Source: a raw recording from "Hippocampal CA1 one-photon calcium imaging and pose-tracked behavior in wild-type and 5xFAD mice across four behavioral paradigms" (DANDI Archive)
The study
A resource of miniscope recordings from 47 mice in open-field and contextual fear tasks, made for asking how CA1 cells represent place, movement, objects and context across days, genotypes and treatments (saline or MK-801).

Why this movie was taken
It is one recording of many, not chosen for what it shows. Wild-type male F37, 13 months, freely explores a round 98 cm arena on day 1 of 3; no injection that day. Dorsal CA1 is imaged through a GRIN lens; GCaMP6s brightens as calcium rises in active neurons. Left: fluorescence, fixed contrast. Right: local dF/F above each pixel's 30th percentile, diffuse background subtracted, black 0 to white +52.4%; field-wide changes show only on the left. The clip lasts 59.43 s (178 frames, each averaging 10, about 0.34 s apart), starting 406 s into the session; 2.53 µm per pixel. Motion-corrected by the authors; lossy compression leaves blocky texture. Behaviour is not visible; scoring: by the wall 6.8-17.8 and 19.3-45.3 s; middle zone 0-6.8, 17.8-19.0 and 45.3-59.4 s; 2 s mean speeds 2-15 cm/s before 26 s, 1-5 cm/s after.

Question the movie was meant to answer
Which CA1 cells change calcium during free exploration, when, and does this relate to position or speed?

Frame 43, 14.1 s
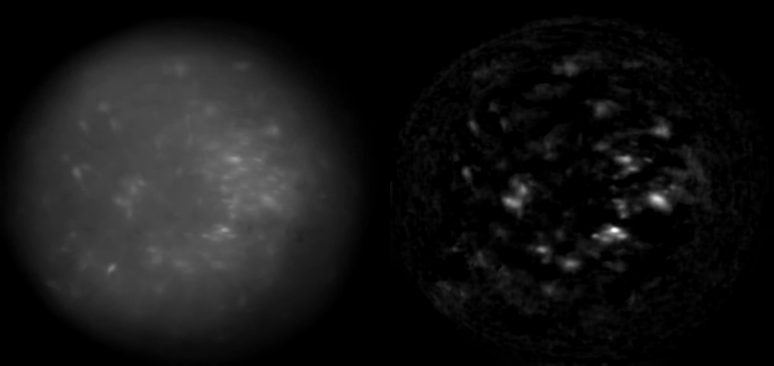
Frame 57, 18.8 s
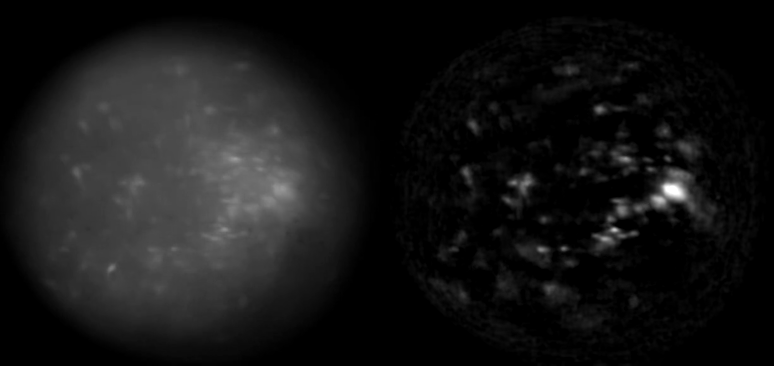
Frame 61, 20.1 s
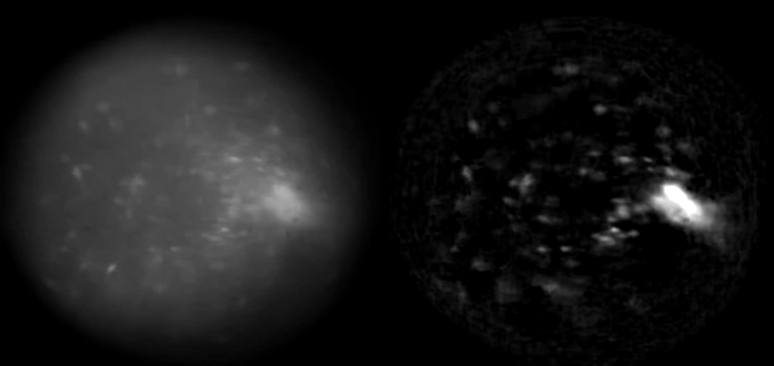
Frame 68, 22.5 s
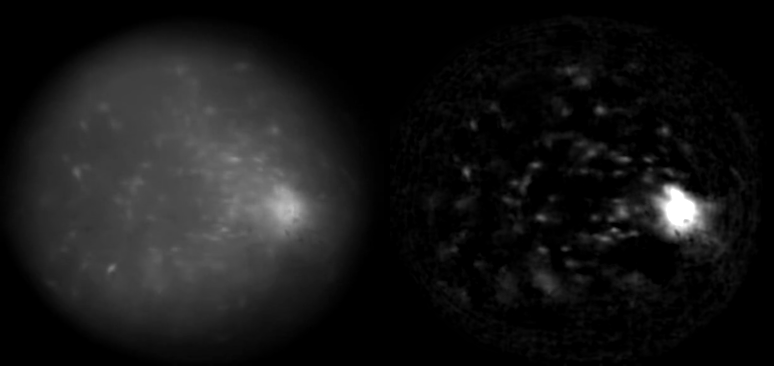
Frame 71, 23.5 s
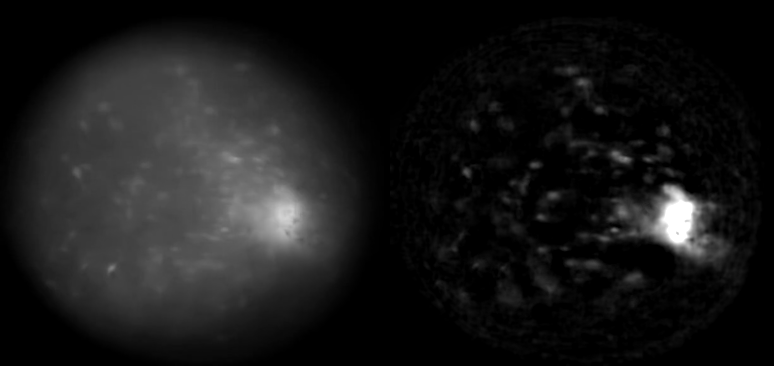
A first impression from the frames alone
A staged build-up of neighbouring sources precedes the wave by about 5 s. Frames show one compact flank source strong by 13.4-14.1 s, a neighbour rising from about 14.4 s and overtaking it by 18.5-18.8 s, and small flank sources active around 15-17 s. The continuous patch follows at 19-20 s. This looks like a nucleation phase, in which a few strongly active neighbours push local tissue past a threshold, and it might make such waves predictable. The causal link is inference, because the same cells could simply be firing by chance beforehand.

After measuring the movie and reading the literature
Neighbouring spots brighten before one hippocampal calcium wave
In one mouse, five neighbouring spots in the hippocampus lit up within a few seconds of each other just before one slow calcium wave started among them, but none of four other waves showed the same build-up and most equally busy patches led to no wave.

The causal test cannot be run on these clips, and the tests that could be run went against a general rule: of five large wave onsets, one shows the staged build-up, and of 51 equally busy local episodes in six movies, six were followed by a wave.

The observation itself holds. A slow wave crosses the right side of this CA1 field between about 18 and 33 s. Before it, five compact sources within about 150 µm brighten: A is half-risen at 13.4 s, C, E and D at about 14-15 s, and B last at 16.5 s (15.8-17.5 s depending on the background ring). Drift is 0.4 px or less, no frames repeat, and the far field is flat; averaging to 0.34 s cannot make such lags. The patch ignites at B, growing from 111 to 4069 pixels between 18.1 and 20.1 s, pausing until 22.8 s, then spreading.

A nucleation phase is a larger claim. B lies between A and C yet rises last, so there is no simple march. C, D and E fade as the wave ignites. B runs smoothly into the patch, so its rise may simply be the wave's own beginning.

Some evidence goes the other way. This spot was unusually busy, at the 97th to 99.9th percentile for the movie in the last 6 s, though the final window includes the wave's own start. Both waves of mouse F37 with visible onsets had some local episode within about 85 µm beforehand, and matched episodes led to waves only in movies that have waves, 6 of 31 against 0 of 20. A weak local coupling is therefore not excluded.

But on day 3 the blob had faded to the 83rd percentile before ignition, A and B were quiet, and the wave began about 230 µm from B. In mouse F34 one wave starts at the 36th-51st percentile with no compact precursor and another follows moderate activity. In 5xFAD mouse F06 two streaks lead by only 1-2 s. The reader's refuting conditions are met for a general rule, but not tested for A and B over a whole session.

The wave resembles the microwaves reported after viral GCaMP expression (PMC11265795), although its crude front fit of 48 µm/s exceeds their 5-25. This dataset used AAV-DJ-CAG-GCaMP6s at about 1e13 vg/ml; an indicator side effect is inferred, not shown. The record mentions no waves and no source paper was found. What is left as new is one anecdote of timing, with cause untested.

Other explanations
1. True nucleation, strongly active neighbours tipping tissue over a threshold (about 0.2). For: rare activity level, and ignition between active sources; 2 of 2 F37 onsets had some earlier local episode. Against: the F34 wave at 29.5 s has no compact precursor (36-51 percentile); 45 of 51 matched episodes lead nowhere; the highest non-wave value in this movie, 0.166 near (196,240), exceeds the 0.148 just before the wave.
2. Chance place or movement firing (about 0.13 as the whole account). The mouse ran by the wall and slowed to 2 cm/s at 14-16 s. Against: B's continuity with the patch. With one wave not testable.
3. Out-of-focus glow of a deeper wave (about 0.05). For: rings around A and B rise 15-20% from 13.5 s. Against: compact, differently timed ring-subtracted signals that survive four ring sizes.
4. Motion, compression, averaging or display artefact (under 0.02): drift 0.4 px or less, far field flat, both panels agree.

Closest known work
Nearest: PMC11265795 (opened in passages): CA1 microwaves after AAV-synapsin GCaMP. Same: region, confined wave, recruitment of neighbouring cells, wild-type and Alzheimer's-model mice; 200-300 µm, 5-25 µm/s, plateau-like. Differs: synapsin and two-photon there, CAG and one-photon here; crude front fit here 48 µm/s, above their range. No pre-wave staging was found in the passages read. Left as new: only the timing of five sources before one wave, as an anecdote.
PMC5550430 (opened in passages): picrotoxin cortical seizures start as a standing wave at the focus and then spread. Similar ignite-then-spread start; region, drug, scale and cause differ.
PMC5879108 (opened in passages): review of seizure imaging, citing reliable spatial recruitment with variable timing; not this event.
PMC10809036 (not opened; abstract): detection of pre-ictal events and wavefronts in two-photon data.
PMC10998915 (not opened; abstract): GCaMP6s in dentate gyrus causes seizures.

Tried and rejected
Drift, duplicate frames, far-field change: rejected as causes.
Ring subtraction for glow: sequence survives; D's place in the order does not.
A check compared a local maximum with a pointwise null (biased upward); replaced by the matched null of a check.
A check single-source follow count (6 of 31 here) was loose and included sources near ongoing waves; replaced by the episode count of a check. Other thresholds there: at 0.10, 5 of 58 followed; at 0.08, 7 of 73.
A check also flagged three small F06 events (433-868 px); not counted as large waves. The F37 day 3 wave already under way at clip start has no visible onset and is not counted; nor is late bright activity in F34 at clip end.
Same cells on F37 day 3 (0.4 px shift, r 0.87): A and B stay at or below 0.05 and the wave starts about 230 µm from B, so same-site nucleation was not seen; E is active at 30-34 s with no wave there.
Per-pixel front speed in a check gave no numbers; only the plane fit (R2 0.75-0.79) is used.

